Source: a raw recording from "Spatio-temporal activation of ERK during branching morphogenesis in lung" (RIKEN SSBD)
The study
The authors image ERK activity in embryonic mouse lung epithelium with a FRET biosensor. They compress isolated buds in Matrigel, stretch or compress planar cultures on a silicone membrane, and image one bud under a MEK inhibitor.

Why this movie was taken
It is the uniaxial stretch case of the planar cultures; a companion movie shows compression. Epithelial cells from dissociated E12.5 lung were grown for 2 days on a collagen-coated PDMS membrane; other lung cell types may surround the cluster. Left: YFP (FRET) emission of the cytoplasmic sensor hyBRET-ERK-NES, grey; nuclei are unlabelled. Right: same field, YFP/CFP ratio, blue (1.09, low ERK activity) through green to red (1.83, high), brightness following fluorescence; colour in dim areas or debris is unreliable, and colours are not comparable between movies. Two-photon, single plane, 0.392 µm/pixel; 15 frames about 3.6 min apart, 0 to 50.7 min. All frames are inferred to follow the stretch (probably starting 1-2 min after it), so there is probably no baseline; its amount and direction in the image are unknown. Frames were refocused by hand and not registered, so jumps in outline or brightness can be focal changes. Ratio smoothed, background subtracted per frame.

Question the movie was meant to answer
After uniaxial stretch, does ERK activity in the epithelial cluster change over time, and if so, how and where?

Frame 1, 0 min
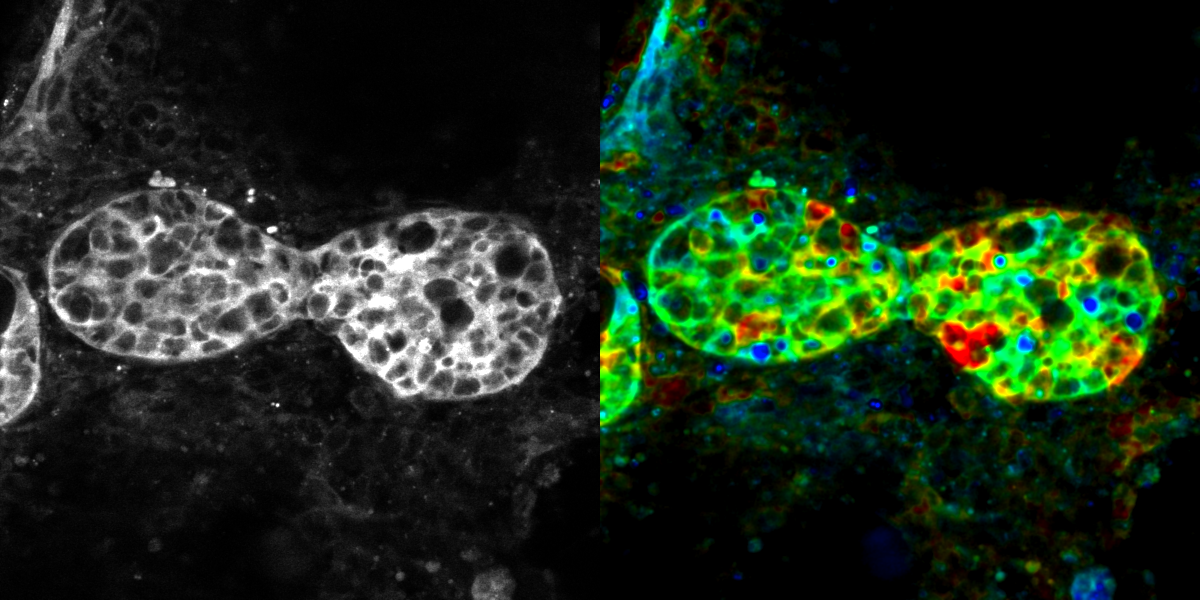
Embryonic lung epithelial cells have packed into a smooth-edged cluster of two lobes joined by a narrow neck, with part of another cluster beside it and dim cells, possibly mesenchymal, around them. Each cell carries a cytoplasmic ERK sensor that is kept out of the nucleus, so the nuclei appear as dark holes; a few larger voids could be small lumens or vacuoles. When ERK phosphorylates the sensor, it folds and FRET rises; phosphatases reverse this, so the ratio follows the balance between the two within minutes. In developing lung, FGF10 from the mesenchyme drives this pathway through FGFR2, Ras, Raf and MEK. In other epithelia, stretch can also feed into it, through EGFR, integrin adhesions or Piezo1 channels. The experiment asks whether pulling on the membrane, and so on the cells attached to it, shifts that balance.

The cluster has probably just been stretched, and ERK activity is already uneven: most cells are intermediate, while a group of adjoining cells at the edge of one lobe, near the neck, is strongly active, and single active cells are scattered elsewhere. Neighbours may be sharing a signal in that group, but without a baseline I cannot say stretch caused it. The small, round, low-ratio spots are probably debris or dying cells.

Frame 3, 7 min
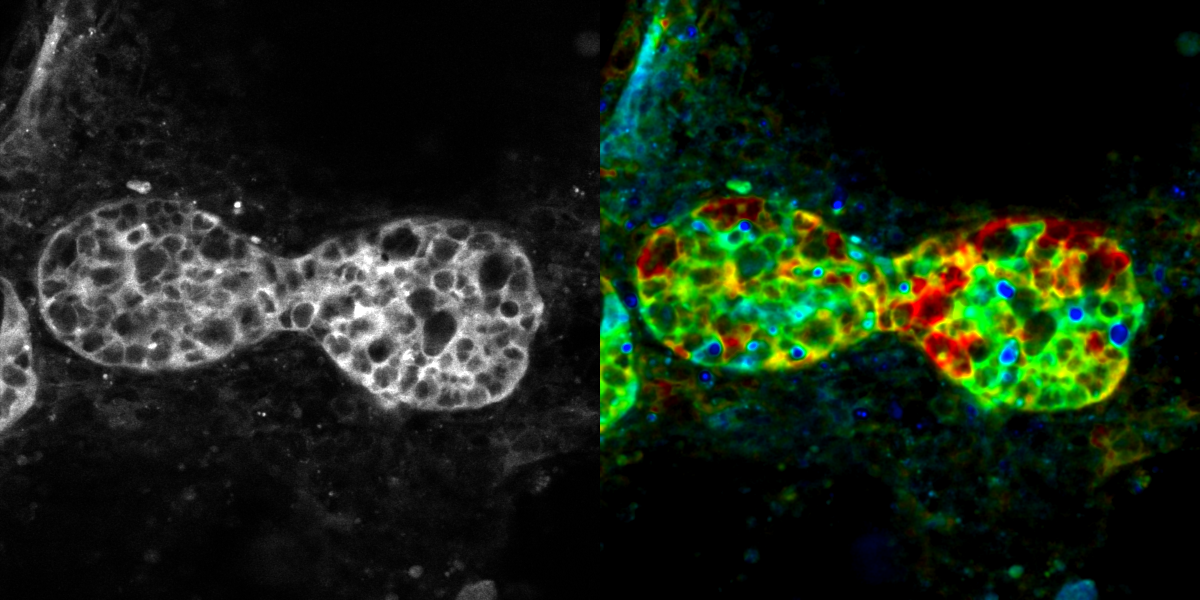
ERK is switching on in more of the epithelium, in patches of adjoining cells that begin at the margin but are not confined to it. The sensor's ratio starts rising along one long edge of the lobe with the original active group by 4 min, when the cluster as a whole has not yet changed, and is higher by 7 min. Cells between that group and the neck also become strongly active, while the group itself stays high; in this lobe the gain from 8 to 24 µm beneath the edge is at least as large as at the edge. In the other lobe the gain is mostly marginal, at the same long edge and at the end away from the neck. The core of both lobes remains intermediate, and a few active cells at the far edge of the first lobe decline, so the response is local.

Minutes are enough for Ras-Raf-MEK signalling without new gene expression. Margin cells may feel more pull through their integrins, or release EGFR ligands that activate neighbours; neither is tested here. Spontaneous ERK pulses could look similar, and focal drift may add to the change in the dimmer edge cells, although many voids remain recognisable.

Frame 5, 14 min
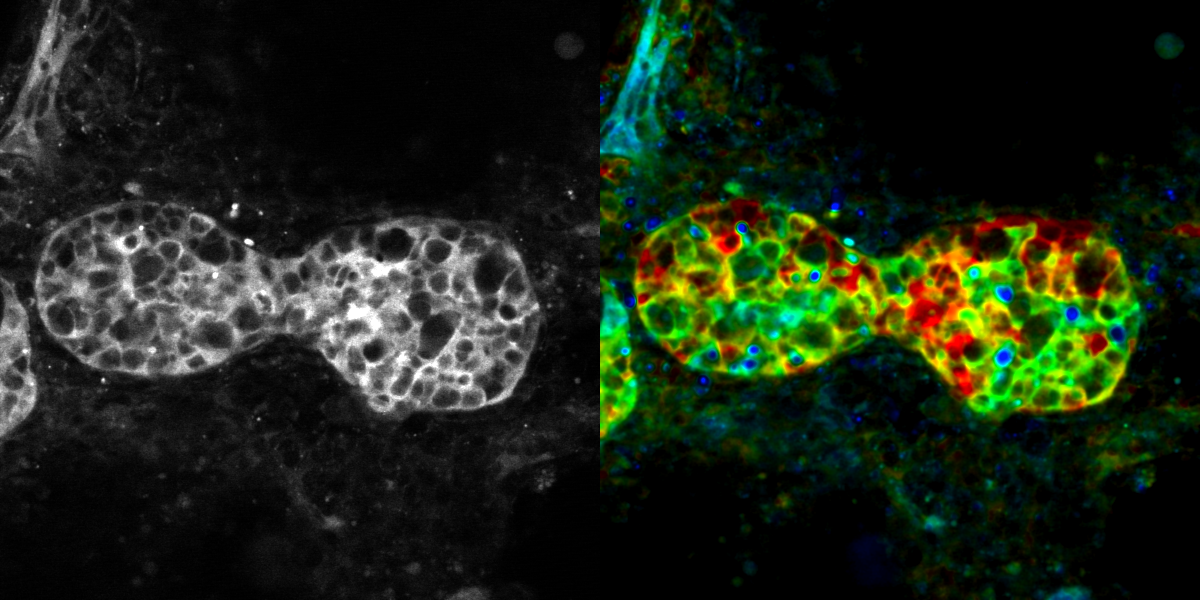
ERK activity stays high and has spread inward as well as along the margins, but the rise is levelling off: the cluster as a whole is no higher at 14 than at 11 min, with about a third of it strongly active. In the lobe that began with less activity, cells along the margin near the neck and just inside it switch on by 11 min and remain active at 14 min. A cell just inside this lobe's older edge patch becomes strongly active only by 14 min. Across the neck, the original group stays active, and cells next to it, farther from the neck, are starting to rise. The core of the first lobe has also risen somewhat, while a central strip in the other lobe stays lowest, so activation has not become uniform.

New activity beside active cells would fit short-range relay, for example by shed EGFR ligands, but neighbours responding to the same pull with different delays could look the same. Nuclei and voids around the neck have changed in outline, so some apparent newcomers may be cells brought into focus. Unprompted ERK pulses in mammary epithelial cells last 20-30 min at low EGF (PMC6387119), so this persistence does not yet separate a stretch response from spontaneous activity.

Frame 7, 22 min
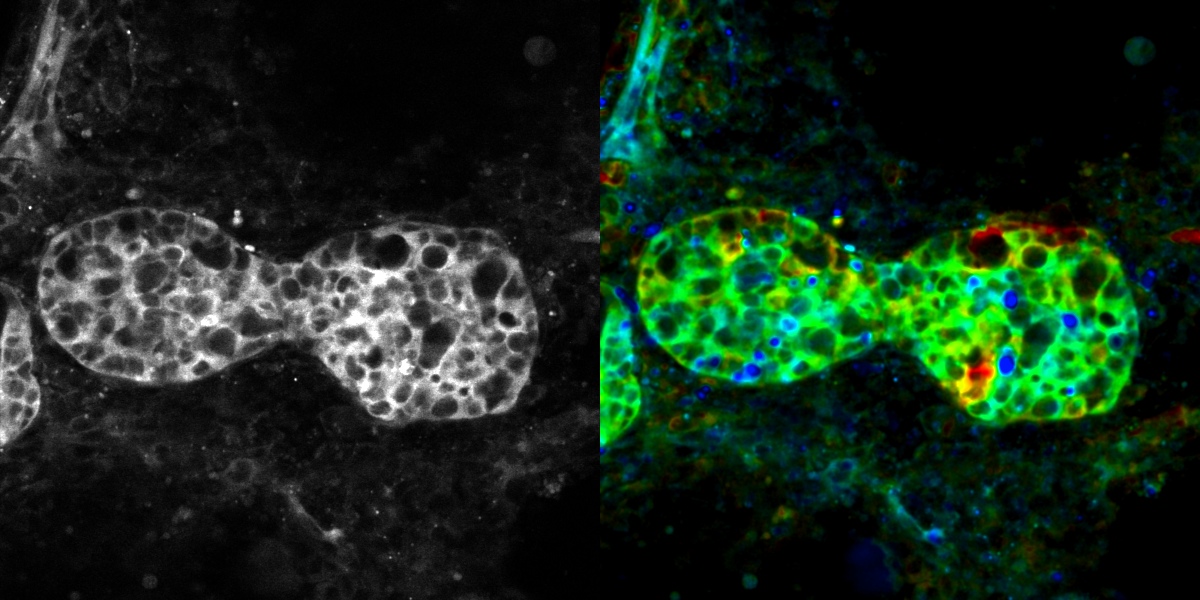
ERK activity is now falling across most of the epithelium, so the rise after stretch looks transient. By 18 min the sensor's ratio has dropped in most marginal patches of the second lobe and in the active cells beside the neck. By 22 min cells that were intermediate are lower too. The original group falls with them and is no longer strongly active by 22 min. Its neighbours about 14 µm farther from the neck do the opposite: intermediate until 7 min, they peak at 18-22 min, so strong activity has passed to adjoining cells. The other surviving patch, along one long edge of that lobe, is shrinking.

In most cells phosphatases are now outpacing ERK on the sensor. This is fast enough for ERK's direct inhibitory feedback on SOS and Raf, or for the initial mechanical input fading as cells and adhesions relax; newly made DUSP phosphatases would probably act later. The late peak beside the original group fits a short relay, perhaps by a shed ligand, or a slower response of those cells to the pull; no wave crosses the cluster. The voids there stay recognisable, so a change of focus is an unlikely explanation, and the bright strand of probable stromal cells keeps a similar ratio, arguing against a purely optical drop.

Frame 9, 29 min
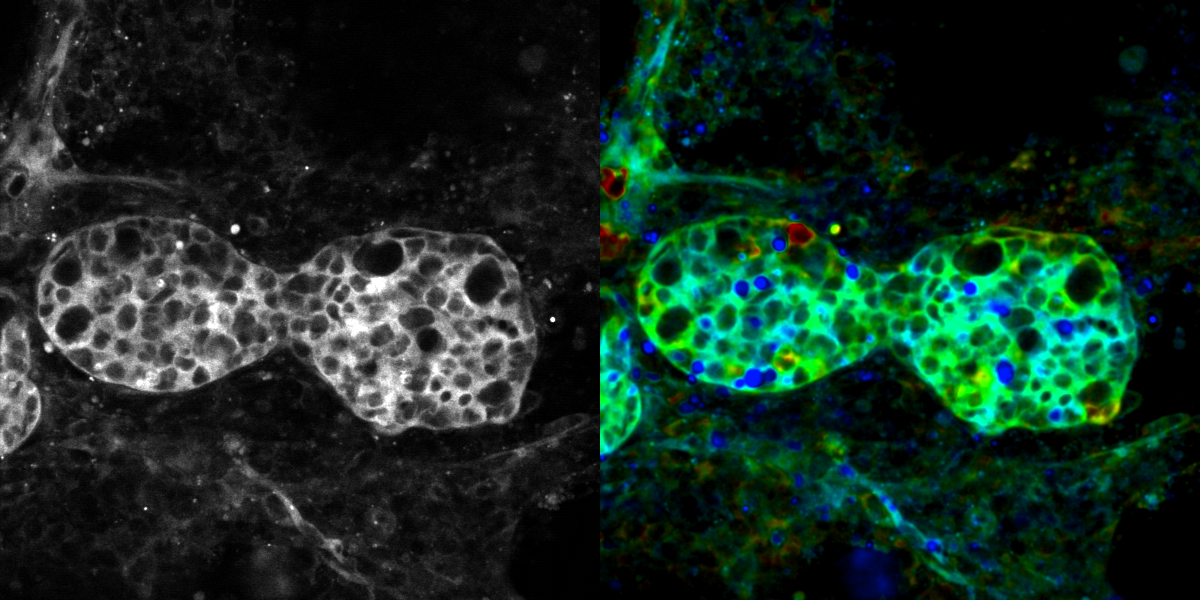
ERK activity keeps falling, and the patches that outlasted the rest are now switching off too. The late-activated cells beside the original group narrow to a small core by 25 min and are only moderately above their neighbours at 29 min, while the active long edge of the same lobe fades over the same period. The interior of both lobes also drops, so the decline is tissue-wide and strips away most of the patchiness. The stromal strand's ratio does not fall with it, which again argues against a purely optical drop, though focus has moved.

Feedback on SOS and Raf, or relaxation of the mechanical input, still fits; newly made DUSPs could be starting to contribute by now. The epithelium is not wholly silent: one cell near the second lobe's margin becomes active by 25 min and stays so, and a small spot appears at the first lobe's far corner by 29 min. Neither has spread, so they look more like sporadic pulses than a second response. A dim, strongly active-looking cell at the second lobe's other edge is less reliable.

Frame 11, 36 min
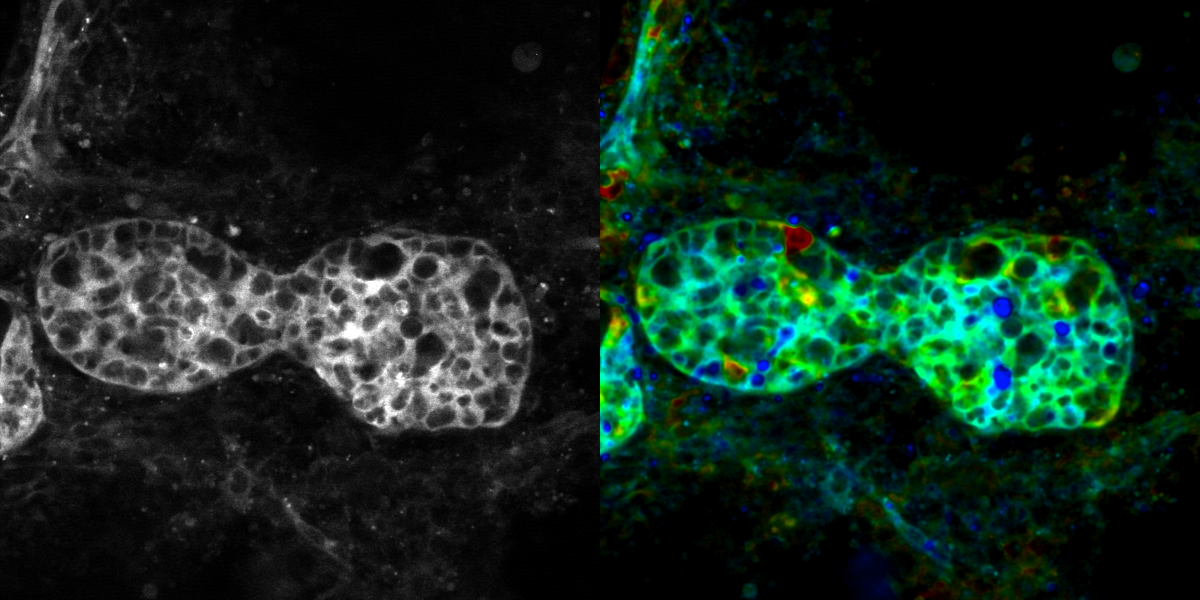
ERK activity is settling at a low, fairly even level, and the fall is slowing. Most of both lobes change little from 29 to 36 min, apart from a slight further drop at the second lobe's far end, and the late-activated patch beside the original group now barely stands out. ERK phosphorylation and phosphatase removal are probably near balance again, though without a baseline I cannot say this is the pre-stretch level.

Single cells still switch on and off. The second lobe's active cell fades by 33-36 min, about 10 min after it appeared, as a sporadic pulse would, whereas the first lobe's corner spot weakens only slightly and persists. A dim cell near the former becomes moderately active by 33 min, another inside the lobe by 36 min, a small dim one on the first lobe's long edge also by 36 min, and the adjacent cluster's edge rises. None of the newcomers has yet recruited its neighbours. Nuclear outlines have changed with focus, so some newcomers may simply have entered the plane. The dim marginal cell still reads extreme, too briefly to tell a pulse from an artefact.

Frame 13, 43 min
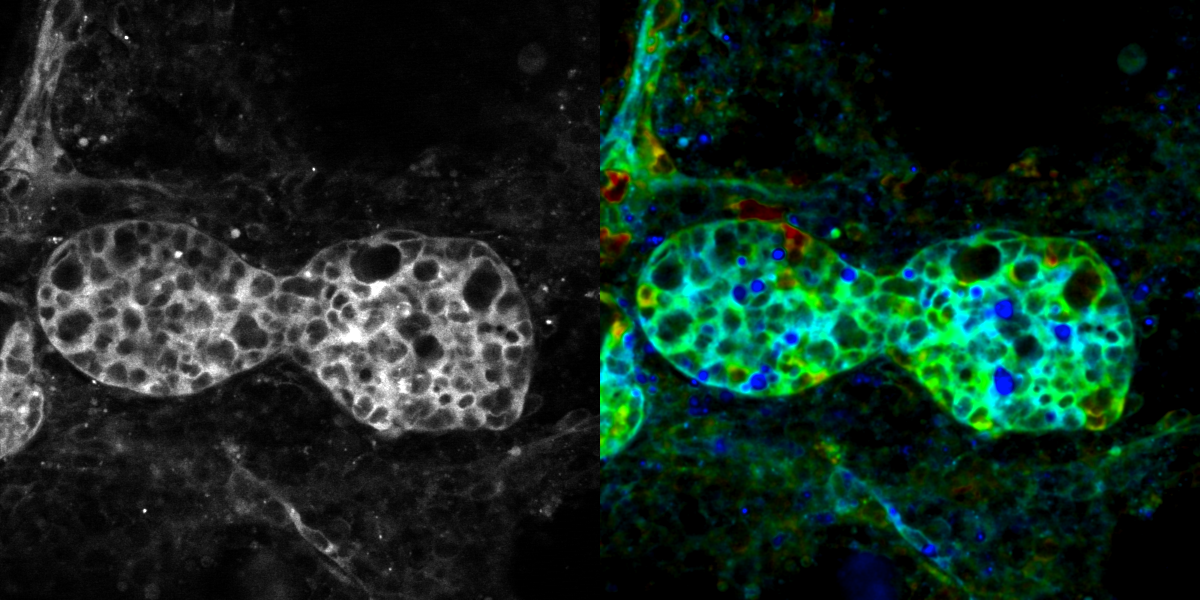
The epithelium stays near its low ERK level, but activity is edging up again in a few places. Along the first lobe's edge beside the neck, where the original group sat, cells have a slightly higher sensor ratio by 43 min. In the second lobe, a small patch on the margin toward the neck switches on by 40 min and persists, and a cell at the far end, already somewhat raised, brightens further. Interior cells change little, so this is far weaker than the first response.

The active interior cell seen at 36 min is no longer evident by 40 min, and the marginal cell that appeared by 33 min keeps fading, consistent with brief, unsynchronised pulses. The edge rise may mean that those cells have recovered from feedback while still receiving growth-factor or adhesion input, but this is a guess. Between 36 and 40 min focus moved enough to change the voids and sharpen stromal strands, so some newcomers may be different cells; most persist at 43 min, when focus is similar.

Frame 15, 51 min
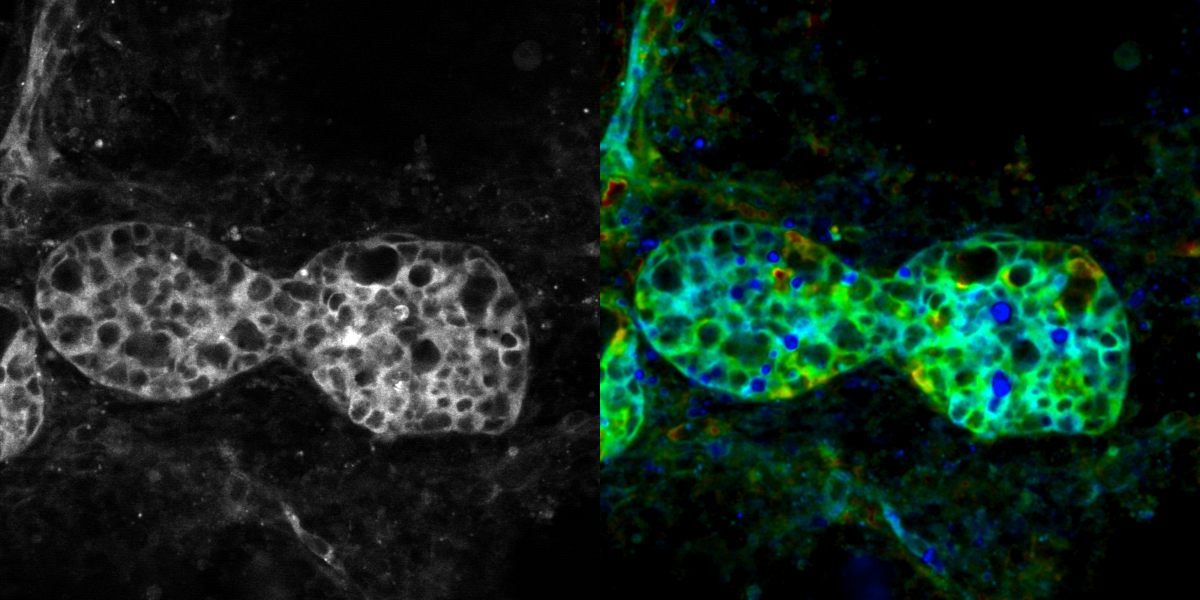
ERK is switching back on at a few separate sites, while the epithelium as a whole stays at its low plateau. In the first lobe, the edge where the original group sat has a higher sensor ratio by 51 min, continuing the rise seen at 43 min, and a spot just inside the lobe is also active. A dimmer patch at this lobe's margin far from the neck rises more strongly over the same minutes. The second lobe's marginal patch toward the neck stays active, with moderately raised cells between it and the neck, and the adjacent cluster's edge is also higher. One interior cell becomes strongly active by 47 min and remains so, while the far-end cell fades.

The return at the original site suggests that those cells are recovering from feedback under persistent local input, perhaps from adhesions or growth factors, but similar returns far from the neck make spontaneous pulsing an equally good explanation. Overall, the movie shows an early rise in marginal patches that spread inward, a broad fall from about 18 min, then scattered weak reactivation. Without a baseline or unstretched control, stretch remains a probable cause.

The dim marginal cell of the second lobe now reads lower, which could be the end of a long pulse; with its signal weak and focus changing, it remains unreliable.

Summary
Embryonic lung epithelial cells balance ERK phosphorylation of the sensor against its removal by phosphatases, so the FRET ratio follows ERK activity within minutes. At 0 min, probably just after stretch, activity was already patchy, with one strongly active group at a lobe's edge near the neck. After 4 min, ERK switched on in more cells, first in marginal patches and then inward, and levelled off at 11-14 min with about a third of the cluster strongly active, against 14% at the start. From 18 min activity fell in both lobes, including the original group, while cells about 14 µm beside that group peaked late, at 18-22 min. By 29-36 min the epithelium was low and fairly even, with about 1% strongly active, and it stayed at that level to 51 min apart from isolated cells and a few weakly reactivated sites, one at the place of the original group. The pattern fits a transient input cut short by negative feedback, or a pull that fades as cells and adhesions relax; the movie does not separate these. The cluster's outline shortens by about 6% along its long axis (internal landmarks by 3%), which could be relaxation or changing focus.

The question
ERK activity does change after the stretch: it rises to 11-14 min, starting in marginal patches and reaching inward, then falls throughout the cluster to a plateau by 29-36 min, below its starting level. There is no overall return by 51 min, only local reactivation. The 0, 14, 29 and 36 min frames show the rise and fall most clearly. In the compression movie the ratio shows no comparable rise; it falls over the first 20 min to a lower plateau. The early rise is therefore the part that looks particular to stretch, whereas the fall may partly be settling after handling. Stretch also raises ERK within 15 min in cultured urothelial cells, through released ATP (PMC5112504). The movie answers the question partly: time course and broad pattern are clear, but with one cluster and no baseline or unstretched control the cause is not. Unknown stretch direction prevents relating activity to the axis of pull, and changing focus makes many single-cell histories uncertain.

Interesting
1. The epithelium falls below its starting level. This could be feedback overshoot, or a return to rest if the first frame was already raised; the similar fall after compression favours the second. Bleaching is unlikely to explain it, because the ratio levels off while fluorescence keeps dropping. I am sure of the drop, not of its cause. Pre-stretch imaging, a mock-handled control, then repeated stretch to look for a refractory period, would test it.

2. Activity passes between neighbours: the original group is high from 0 to 14 min and then falls with the rest, while adjoining cells farther from the neck stay intermediate until 7 min and peak at 18-22 min. A shed EGFR ligand or ATP could carry this, or those cells could simply respond later. I am fairly sure of the sequence, because the same voids mark the place, but not of the mechanism. Nuclear tracking in z-stacks, with EGFR, ADAM or purinergic inhibitors, would help.

3. The probable stromal strand does not share the epithelial rise and fall; its ratio stays low and drifts up slightly while epithelial ERK drops, perhaps partly because different cells come into focus. Its cells may lack the response, or be less strained or differently attached; in bladder, distension activates ERK in the urothelium but not the smooth muscle (PMC5112504). I am fairly sure of the contrast, unsure of cell identity. Lineage markers and strain mapping with membrane-bound beads would test this.

